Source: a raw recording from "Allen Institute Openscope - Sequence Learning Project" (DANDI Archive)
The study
Head-fixed mice on a running wheel passively watch three 2 s natural movie clips (A, B, C) while two-photon microscopy images four visual cortical areas at two depths each. Random-order sessions come before and after training on the fixed order A-B-C. The study asks whether neurons come to predict a learned sequence, and whether this is common to several areas.

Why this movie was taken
It is one of many recordings, not chosen for its content; a random-order session after three recorded training sessions, 62 min in. Awake male mouse 686381 (137 days; Cux2-CreERT2;Camk2a-tTA;Ai93), anteromedial visual cortex (AM), 171 µm deep. GCaMP6f in upper-layer excitatory neurons brightens when a cell fires. Left: fluorescence. Right: dF/F against each pixel's clip median, 0% black to +55% white; flickering speckle is noise. 142 frames, about 0.42 s apart (4 raw frames averaged), 0 to 59.33 s; 1.21 µm pixels; single plane, motion-corrected, smoothed. Brief events are blurred in time. Onsets (s): B 0.8, 14.8, 18.8, 24.8, 28.8, 30.8, 32.8, 34.8, 40.8, 48.8, 58.8; A 4.8, 6.8, 38.8, 50.8; C 20.8, 44.8, 54.8; grey screen in the other 2 s slots. Running speed 0 to 1 cm/s.

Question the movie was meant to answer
Which cells, if any, change in brightness, when, and is there any consistent relation to the clips or grey screen?

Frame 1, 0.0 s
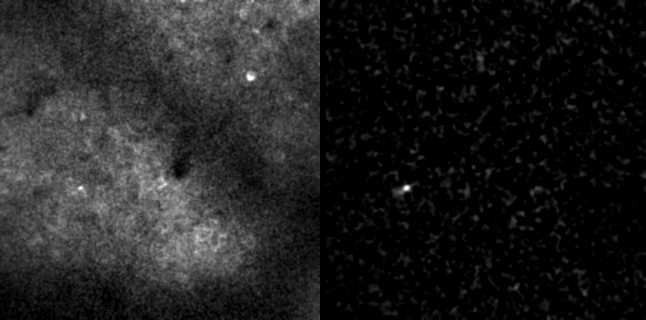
Layer 2/3 pyramidal neurons of area AM, a higher visual area, lie here among neuropil, the mesh of dendrites and axons that gives the diffuse, grainy GCaMP6f glow. When such a cell fires, calcium enters through voltage-gated channels and binds GCaMP6f. Brightness rises within tenths of a second and decays more slowly, so each event outlasts its spikes. AM neurons receive input from primary visual cortex, the thalamus and other cortical areas, and upper-layer firing is typically sparse. The clips now come in random order, so this minute can show whether any cell follows a particular clip or grey, but few repeats make that a weak test of learned prediction.

The mouse is viewing grey, 0.8 s before clip B, and the population is nearly silent. One small structure is well above its own median, a compact bright spot with a fainter extension beside it, perhaps part of a soma with a process. Its activity began before or at the first frame, so clip B cannot have caused it. Another bright spot, across the dark band, has no matching dF/F signal, so its calcium or indicator level is probably steadily high. The dark band and pit are probably blood vessels or their shadows, where absorption hides labelled cells. The remaining dF/F speckle, including the close-up, shows no convincing cell.

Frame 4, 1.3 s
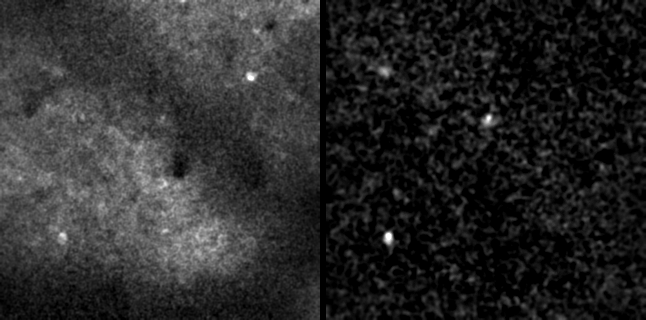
Clip B has now begun, and two compact structures brighten about 0.5 s after its onset: one probable soma in the lower left of the tissue, also newly visible in raw fluorescence, and one beside the dark band. They rise about 62% and 39% above their surroundings and are candidate B responses, probably calcium entry during spiking, though one presentation cannot separate this from spontaneous firing. The speckle also rises because the whole field brightens by about 3%. The gain is as large over the dark band as over bright tissue, which suggests light from the screen reaching the detector rather than neuropil input.

Other activity began too early for B. During grey, at 0.4 s, several spots appear across the upper-left tissue and one more centrally. By 0.8 s the upper-left signal resembles a cell body with a process, and it is still there at 1.3 s.

The first bright spot falls from about 53% to 12% between 0.4 and 0.8 s, leaving a faint patch beside it. Decay after firing stops can explain this, since GCaMP6f half-decay was about 0.14 s in another mouse line (PMC4177405).

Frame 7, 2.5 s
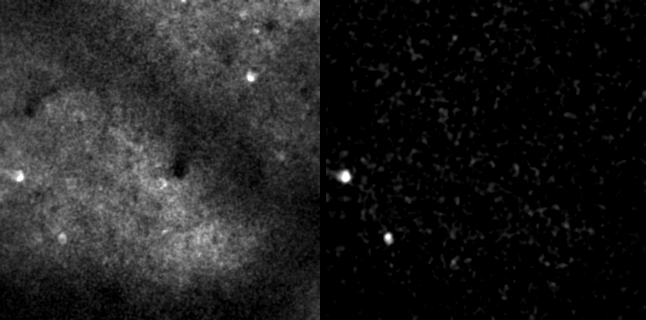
Under clip B the layer 2/3 population fires sparsely and one cell after another, with no shared volley. The lower-left neuron strengthens to a peak at 1.7 to 2.1 s and is fading by 2.5 s, when raw fluorescence hints at a bright rim around a darker centre. That fits a pyramidal soma whose nucleus excludes GCaMP6f, and the slow rise suggests several spikes rather than one.

Other cells are briefer. The one beside the dark band lasts through 1.7 s and is nearly gone by 2.1 s. Two on the left and one higher up appear at 1.7 s, weaken, and vanish by 2.5 s. A separate neuron near the left edge then lights strongly within one frame, with a short extension that may be a dendrite, about 1.7 s into B.

These staggered times could reflect preferences for different moments of the clip, or spontaneous firing. The field-wide speckle falls while B still plays, and by 2.5 s dark band and bright tissue have dimmed by the same amount, as expected if the clip's own changing brightness leaks into the image.

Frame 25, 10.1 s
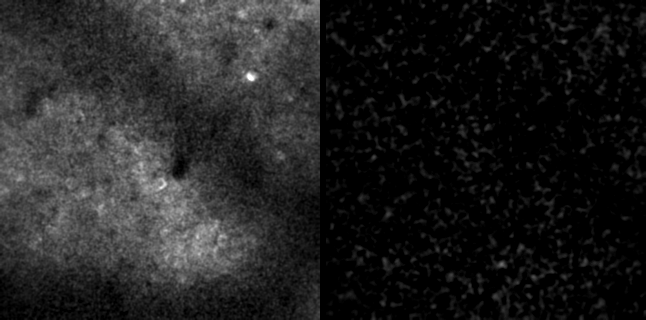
Clip A drives its own relay of layer 2/3 neurons, which repeats when A plays twice in a row. In the first A, three small structures in different parts of the field light at 5.0 s. A lower-right neuron follows at 0.7 s into the clip, a centre-left neuron at 1.1 s, and a small structure on the far side of the dark band near the end, at 6.7 s. In the second A, two of the three early structures return at 7.2 s. The lower-right neuron then rises about 96% at 0.8 s, the centre-left neuron peaks at 1.2 s, and the far-side structure returns as A ends. Two similar runs make these good A candidates.

Clip B's end had not silenced the population. The lower-left neuron dropped almost to baseline by 2.9 s, then rose about 51% at 3.8 s, so it fired again in grey. The right-hand neuron was strongly active from 3.4 to 4.2 s, also in grey, and more weakly during the second A.

As grey returns at 8.8 to 9.3 s, diffuse brightening appears in patches and is strongest in the brightest tissue, which suggests real neuropil input. By 10.1 s no convincing cell remains active.

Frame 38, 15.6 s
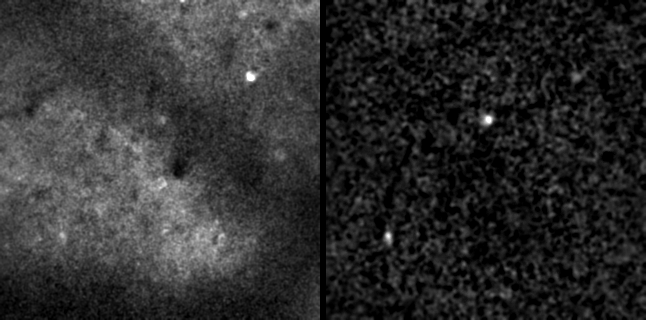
The layer 2/3 population is mostly quiet through six seconds of grey, then clip B returns and two neurons light up where my earlier B candidates were. The compact structure beside the dark band is already lit at 15.1 s, 0.3 s into the clip. At 15.6 s it is stronger and the neuron in the lower-left tissue has joined it; both were dark at 14.7 s. A second B response at the same two places makes spontaneous firing less likely, though two trials remain few.

The right-hand neuron behaves differently. It brightens weakly at 11.8 s, dims, forms a faint ring by 13.9 s, consistent with a soma whose nucleus excludes GCaMP6f, and flares at 14.3 to 14.7 s, all before B. Having fired before in grey and during A, it is partly spontaneous. By 15.6 s it is gone, as expected when calcium clears after a short burst.

The field-wide speckle again rises early in B. At 15.6 s dark and bright tissue gain the same amount, so light from the clip, rather than neuropil input, is the better explanation.

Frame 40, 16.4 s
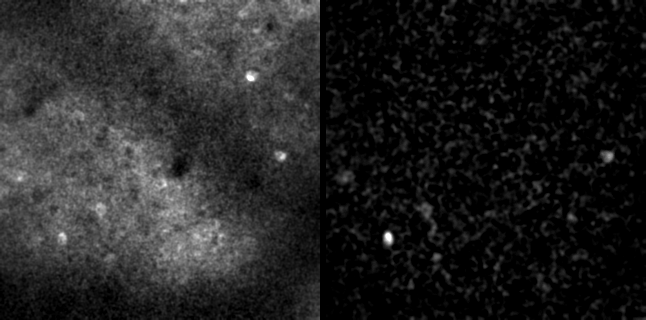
The lower-left neuron is now the strongest candidate for a repeatable B response. Its GCaMP6f signal rises sharply between 15.6 and 16.0 s and stays high at 16.4 s, 1.6 s into the clip. The first B gave a similar climb around one second in, so continued spiking to a particular part of the clip is plausible, though this is only a second trial.

The small structure beside the dark band has fallen from about 54% to 11% by 16.0 s, again active early and briefly. One frame is long enough for GCaMP6f to lose most of a short transient, so its firing probably stopped soon after 15.6 s.

By 16.4 s the right-hand neuron is moderately active again, its second late or post-clip signal around B. Weaker signals appear at centre-left and near the left edge; the latter is at the place of the neuron that lit late in the first B, and at a similar 1.6 s into the clip. The cell just above it brightened slightly at 16.0 s, also as in the first B. The field-wide speckle falls again, as it did late in the first B, following the clip's brightness.

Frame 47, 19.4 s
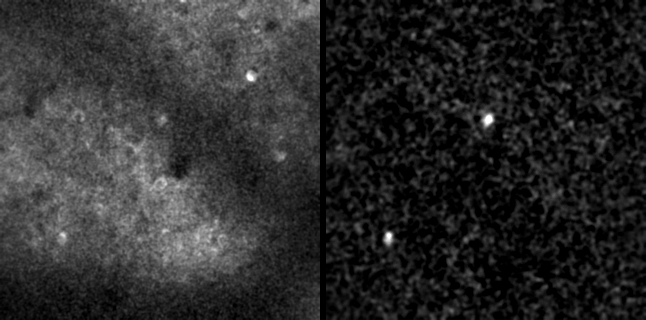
Two layer 2/3 structures light up for the third time in three B presentations. At 19.4 s, about 0.6 s into the clip, GCaMP6f is bright both in the structure beside the dark band, which had only a faint trace at 18.9 s, and in the lower-left neuron, which was dark by 17.3 s. Near silence through the intervening grey, followed by joint return, strengthens the case that B drives both. Neither responded in the two A's so far; C has not yet been shown.

The right-hand neuron instead peaks at 16.8 s, as B gives way to grey. It falls to about a third of its peak by 17.7 s but then holds that level through 18.9 s, longer than clearance of one burst should take, so it probably keeps firing at a low rate in grey. It is weaker early in this B. A response to the end of the clip is possible, but its earlier firing in grey and A shows it is not tied to B alone.

The field-wide speckle rises early in B again, equally over dark and bright tissue. That fits light from the clip, which adds a few per cent everywhere and cannot produce these compact signals.

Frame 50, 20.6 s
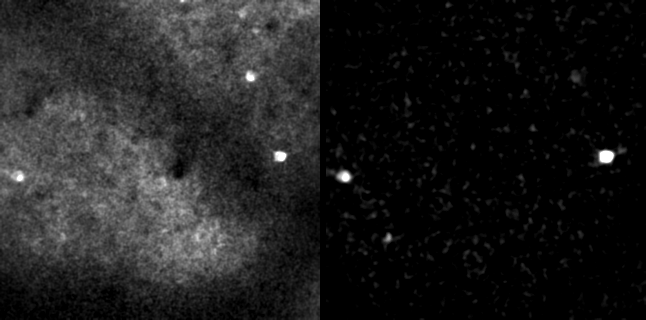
Clip B now recruits layer 2/3 neurons in turn, and the order resembles the earlier presentations. The structure beside the dark band stays active at 19.8 s and is nearly gone by 20.2 s. The lower-left neuron doubles to about 96% at 19.8 s, about 1 s into the clip, then fades to about a third of that by 20.6 s as calcium clears.

At 20.6 s, 1.8 s in, a neuron near the left edge and the right-hand neuron both light strongly within one frame, with short extensions that may be dendrites. The left-edge cell fired at nearly this time in the first B and weakly in the second, making it a late-B candidate. The right-hand cell also peaked as the second B ended, so part of its activity may be tied to late B despite its firing in grey and A. A separate cell just above the left-edge neuron flashes mainly at 19.8 s, about 1 s in, close to its time in the first two B's.

The field-wide speckle falls late in B for the third time, by the same amount in dark and bright tissue, as the clip's own brightness changes would produce.

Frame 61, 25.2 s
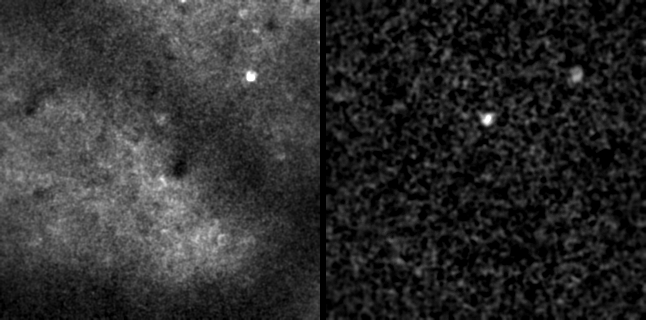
The return of clip B recruits the structure beside the dark band for a fourth time. It was dark at 24.8 s and is bright at 25.2 s, about 0.4 s into B. The lower-left neuron is not yet convincingly active, consistent with its later place in the order.

The first C gives a useful contrast. The early structure stays silent from 21.0 s through C and the following grey. The lower-left neuron has cleared by 21.0 s and also stays silent, which favours B selectivity. The left-edge neuron's late-B signal has also cleared by 21.5 s. C instead coincides with a brief signal from a different cell, at the upper edge of the dark band, 1.1 s in.

The right-hand neuron is silent late in C, then fires at 23.1 s, about 0.3 s into grey. It has now been active around the end of three B's and one C, so the end of a clip may matter more than its content.

The steadily bright cell across the dark band rises modestly above its median, so its calcium may not be constant. Field-wide speckle falls strongly late in C and returns early in B, with equal gain over dark and bright tissue, which fits each clip's brightness rather than neuropil input.

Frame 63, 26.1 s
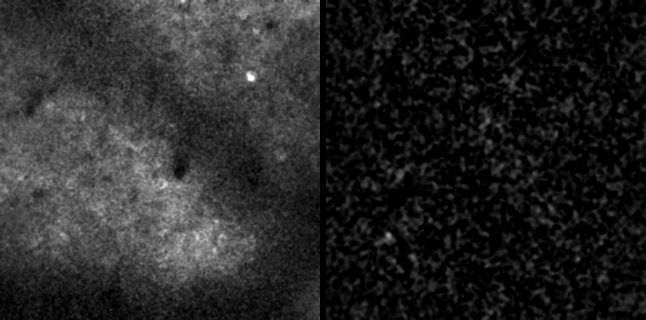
Clip B again engages its two candidate neurons in sequence, now for a fourth time. The structure beside the dark band stays strongly active at 25.7 s, 0.9 s into the clip, then is almost gone by 26.1 s. The lower-left neuron first shows convincing GCaMP6f signal at 25.7 s, so it again follows or overlaps the end of the early response. The repeated order suggests that each cell is driven by a different moment of B.

The lower-left signal is weaker so far this time. It is about 35% at 25.7 s and 23% at 26.1 s, 1.3 s in, when it was near or above 100% in the first two B's, probably because the cell has fired fewer spikes. The early structure's fall, from 48% to 11% in one frame, matches its earlier ones and fits ordinary decay of a brief transient.

The steadily bright cell loses its modest rise by 25.7 s, and the field-wide speckle falls once more with the clip. No late-B neuron is active yet.

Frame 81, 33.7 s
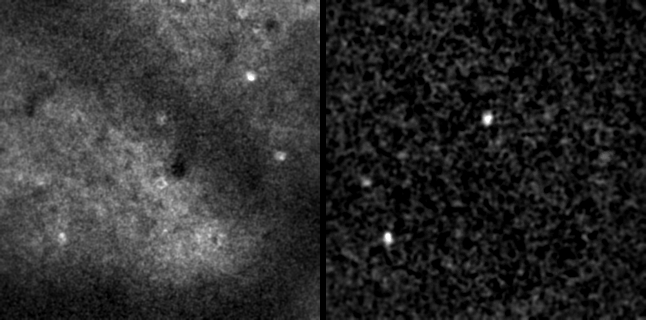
Clip B's late neurons finish the fourth presentation, and back-to-back B's then run the candidate sequence again and again. At 26.5 s, 1.7 s into the fourth B, the left-edge and right-hand neurons light strongly and the lower-left neuron rises to its peak for that clip, so its weak start was a late response rather than a failed one. The right-hand signal outlasts the clip by about 0.6 s.

After near silence at 28.6 s, the early structure peaks 0.7 s into the fifth B, the lower-left neuron at 1.5 s, and the left-edge and right-hand neurons late, from 1.5 to 1.9 s. The sixth B follows at once: the early structure is lit alone of the B pair at 0.3 s and peaks at 0.8 s, the cell above the left-edge neuron at 1.2 s, and the left-edge neuron at 1.6 s. By 33.7 s, 0.9 s into a seventh B, the early and lower-left cells are both strong, probably where their responses overlap. With no grey between these clips, a grey-to-movie transition cannot explain the repeats; locking to B's content fits better.

The right-hand signal at 31.1 s is probably carry-over from the preceding B, since it was already strong at 30.7 s and fades afterward.

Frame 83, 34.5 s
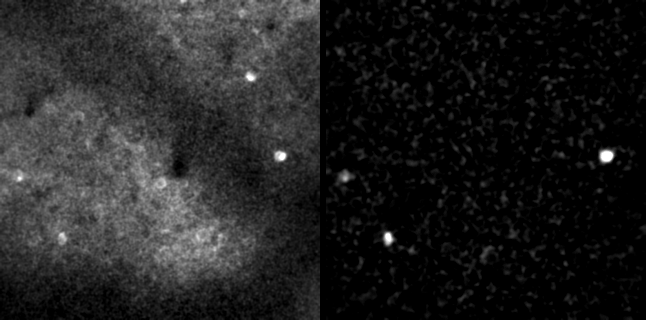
Within this single presentation of B, activity in layer 2/3 passes from the early cell to the late ones, the whole candidate sequence in one run. The structure beside the dark band halves by 34.1 s and is gone at 34.5 s. The lower-left neuron peaks at 34.1 s, 1.3 s into the clip, and remains bright. The right-hand neuron, barely above its median at 33.7 s, turns on strongly by 34.1 s and is stronger still at 34.5 s, probably through sustained spiking. The left-edge neuron joins last, moderately, at 1.7 s.

The right-hand cell ignites well inside B, with no grey nearby, so late-clip content explains it better than an offset response; its signal early in this clip was probably carry-over from the one before. Two weak neighbours of the left-edge neuron fade as these cells rise.

Speckle falls late in B again, as the clip's brightness drops, but that even change across the field cannot produce this ordered hand-off between separate cells.

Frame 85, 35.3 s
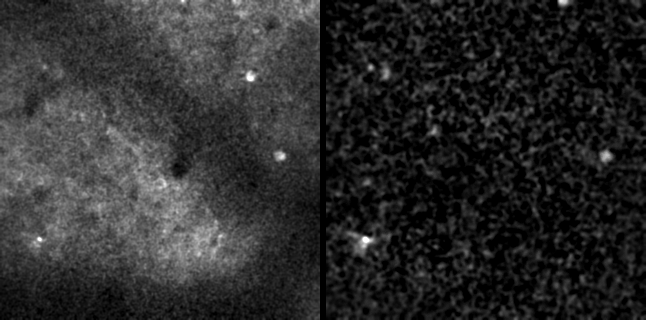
A fourth B in a row starts straight after the third, so the late responders of one presentation overlap the early responders of the next. At 34.9 s, just after the switch, the right-hand neuron is still strong and the left-edge neuron faint, and by 35.3 s the right-hand signal is only moderate. Carry-over as calcium clears explains this better than a new response. The lower-left neuron falls from about 66% to 14% within one frame, quick but possible if it stopped firing before the switch.

About 0.5 s into the new B, a neighbouring cell, closer to the tissue's left margin, lights strongly, with fine extensions that are probably dendrites. It lies about 28 µm from the lower-left neuron and was silent in all earlier B's, whose lower-left signals all came from the usual cell. Upper-left spots light with it at the same places as in grey at 0.4 s, together with one at the top edge, so this looks like a spontaneous event in a small group rather than a B response.

The early structure is at most weakly active, about 10 to 15%, the poorest of its eight B presentations. Field-wide speckle rises evenly again, following the clip.

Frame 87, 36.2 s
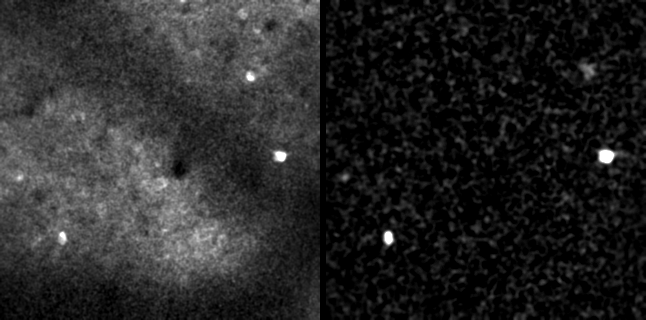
Clip B again drives the handover to middle and late cells. About 1.0 s into this eighth presentation, the lower-left neuron goes from silent to strongly active within one frame, and it stays bright at 1.4 s. The neighbour toward the tissue margin weakens as it rises and is almost lost by 36.2 s. The neighbour has fired in this B only, so its different timing does not show that it prefers another moment of the clip.

The right-hand neuron, down to a moderate signal at 35.3 s, climbs strongly by 35.8 s and further by 36.2 s. Calcium clearance cannot produce this rise, so the cell has fired again. It starts slightly earlier than in the previous B, so its timing is not exact.

The weak spot beside the dark band is gone by 35.8 s. Two neighbours of the left-edge neuron flash then, 1.0 s into B, as they did in the previous one, before the left-edge cell itself faintly appears at 36.2 s. A cell at upper right brightens by about a quarter at 1.4 s, close to when it was faintly lit in earlier B's, so it may be a weak B responder. Speckle falls once more with the clip.

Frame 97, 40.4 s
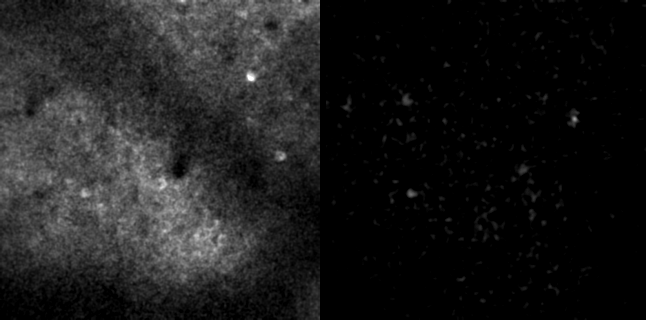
Clip B's late neurons fall silent as grey begins, then A recruits its own set of layer 2/3 cells, for the third time in three A's. The left-edge neuron peaks at 36.6 s, late in B, and with the right-hand neuron is still strong at 37.0 s, when the lower-left neuron is nearly off. Both late cells are weak at 37.4 s and dark by 38.3 s, as expected when calcium clears. The right-hand neuron then fires again at 38.7 s, in grey before A.

In A, two structures appear at 0.3 s, at the places lit early in both earlier A's. The lower-right neuron lights strongly at 0.8 s, then the centre-left neuron rises about 61% at 1.2 s, when the lower-right signal is already fading. At 40.4 s the small far-side structure near the dark band and upper-left tissue brighten weakly, as they did late in both earlier A's.

This is the earlier A order again, after a long run of B's. The early and lower-left B cells stay silent throughout, so each clip engages different neurons. The field dims evenly late in A, which fits a darker part of the clip.

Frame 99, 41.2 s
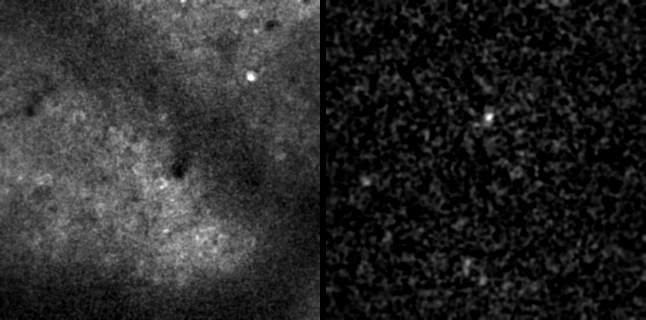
Clip B's early responder fires again as A gives way to B, the ninth B of this minute. The structure beside the dark band is dark at 40.4 and 40.8 s, then GCaMP6f is strong about 0.4 s into B, with a small matching spot in raw fluorescence. After its weak showing in the eighth B, this favours a real but variable response. Here B follows A directly, so neither preceding grey nor a preceding B is needed. The lower-left neuron is only marginally active, consistent with its later place in the order.

The last cell of the A sequence also completes its run. The small far-side structure near the dark band grows from about 25% at 40.4 s to 45% at 40.8 s, as A ends, and is fading by 41.2 s. It did the same at the end of both earlier A's. The right-hand neuron, which lies close by, is quiet at 40.8 s.

Speckle returns strongly and evenly as B's brighter opening replaces late A. A neighbour just inward from the left-edge neuron is weakly active, and faint spots near the bottom of the tissue remain uncertain.

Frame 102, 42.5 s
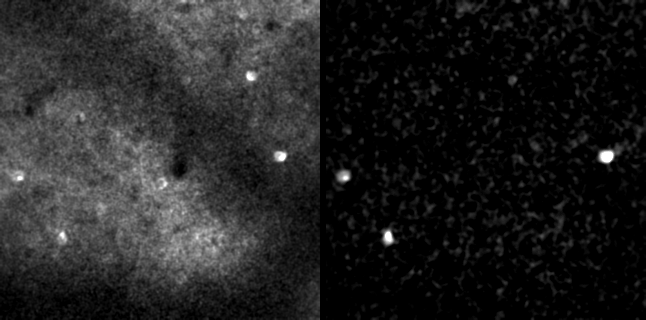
Clip B's ninth presentation runs through early, middle and late responders, this time directly after A, so the sequence does not depend on grey or another B coming first. The structure beside the dark band strengthens at 41.7 s, 0.9 s into B, weakens sharply by 42.1 s and is gone at 42.5 s. The lower-left neuron appears moderately at 41.7 s and climbs through 42.5 s, peaking later than in several earlier B's, probably through continued spiking.

At 1.7 s, the left-edge and right-hand neurons light strongly within one frame, much as in the third and fourth B's. The right-hand cell was quiet from 40.8 to 42.1 s, so this is new firing. The neighbour just inward from the left-edge cell had been weakly active at 41.7 s, then was gone by 42.1 s.

A weaker cell above the early structure brightens at 41.7 to 42.1 s; it was also faintly lit about 1 s into the fifth and eighth B's, so it may be a weaker B responder. Speckle falls late again, in step with the clip.

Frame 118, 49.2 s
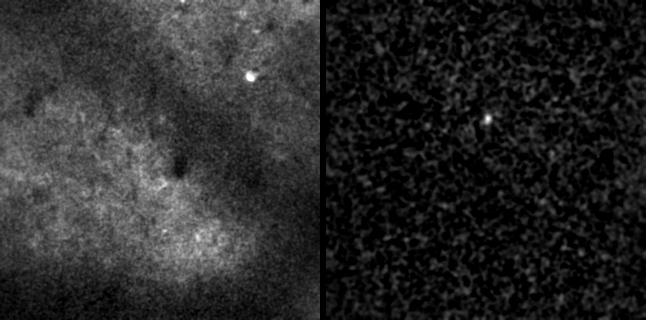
Clip B's early responder fires again at the tenth B, after a stretch in which none of the three most consistent B cells follows C. Their calcium has cleared by 43.8 s, in grey, and by 44.6 s the population is nearly silent. During C, at 45.9 s, several weak spots appear along the upper edge of the dark band and one at upper left. One of the upper-edge cells also lit 1.1 s into the first C, the same moment of the clip, so it is a tentative C candidate.

The right-hand neuron starts at 46.7 s, just before C ends, is bright at 47.1 s, 0.3 s into grey, and is fading by 48.0 s. It was also active just after the first C, so late-B firing is only part of its activity. The upper-left cell is stronger in grey at 48.0 s, which argues against a pure C response.

At 49.2 s, 0.4 s into B, the structure beside the dark band lights compactly. A faint patch seen in grey at 48.8 s lies about 10 µm to one side and is probably a different structure. The lower-left neuron is only marginal, as its later place predicts. Speckle again rises evenly early in B.

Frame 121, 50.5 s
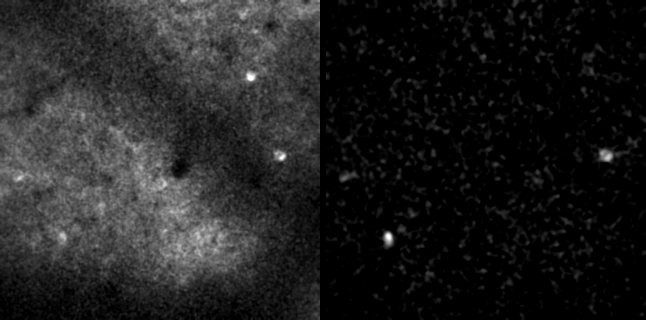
Clip B's tenth presentation again recruits its early, middle and late neurons in turn, with preceding grey rather than another clip. The structure beside the dark band stays strong 0.9 s into B, falls by half at 1.3 s and is gone by 1.7 s. The lower-left neuron goes from barely active to very bright by 0.9 s, overlapping the early cell, then stays strong and weakens only modestly, probably because spiking continues before calcium begins to clear.

At 1.7 s, the right-hand neuron lights strongly within one frame and is obvious in raw fluorescence, while the left-edge neuron appears weakly to moderately. Both were dark at 1.3 s, so this is new late-B firing. The cell just inward from the left-edge neuron flashes at 0.9 s and is faint by 1.3 s, as it did in several earlier B's, suggesting neighbouring cells follow different moments of the clip.

Speckle drops sharply late in B again, evenly across dark and bright tissue, so the clip's brightness explains it and not a change in the cells.

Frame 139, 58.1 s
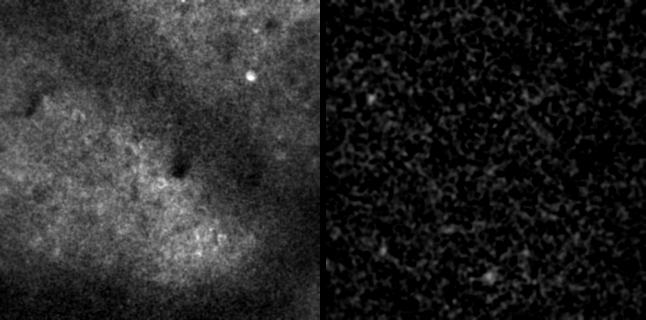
Clip A recruits its own neurons for the fourth time in four presentations. At 51.3 s, 0.5 s in, one of the early A structures at the lower centre-left is active and the lower-right neuron is weak, its poorest A response. At 51.8 s the centre-left neuron is intensely active and stands out in raw fluorescence, peaking at 52.2 s, 1.4 s in. It fired at about 1.1 to 1.2 s into every earlier A. The small far-side structure near the dark band follows at 52.6 s, again at the end of A. The early and lower-left B cells are silent; the right-hand signal is fading carry-over from B.

By 53.0 s, in grey, most signals have cleared, although the right-hand neuron flickers at 53.4 s. In C, two cells at the upper edge of the dark band light together at 56.0 s, 1.2 s in. Both were weakly lit at that moment of the second C and one in the first, so C probably has followers too. The right-hand neuron then fires at 56.8 s, as C ends, having been active around the end of both other C's.

At 58.1 s, before B returns, only weak spots remain, and the field is only slightly brighter than usual.

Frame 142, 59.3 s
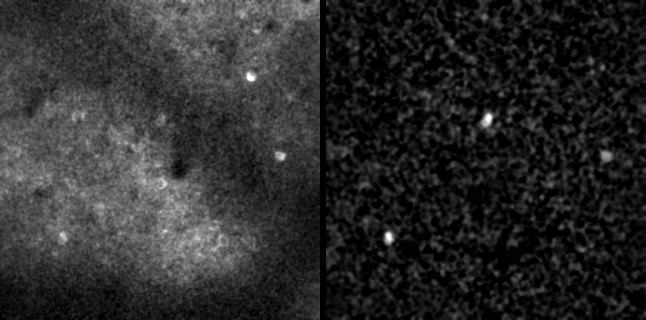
Clip B's early responders fire once more as the eleventh presentation begins. The structure beside the dark band is absent at 58.9 s and strong at 59.3 s, about 0.5 s into B; the faint trace at 58.5 s lies about 10 µm to one side. The lower-left neuron, weakly lit at 58.9 s, brightens with it and shows in raw fluorescence. It is in its usual place, well away from the neighbour nearer the tissue margin, which stays silent.

The right-hand neuron flares at 58.9 s, within about half a second of onset at most, then falls to moderate as calcium clears. That is more than a second earlier than its usual place in B and weakens a pure late-clip explanation: the cell often fires late in clips, but spontaneous firing contributes.

Across the minute, the early structure, the lower-left neuron and the left-edge neuron track B most consistently, with varying strength, while a separate set tracks A. Random order and one session cannot show whether training created this.

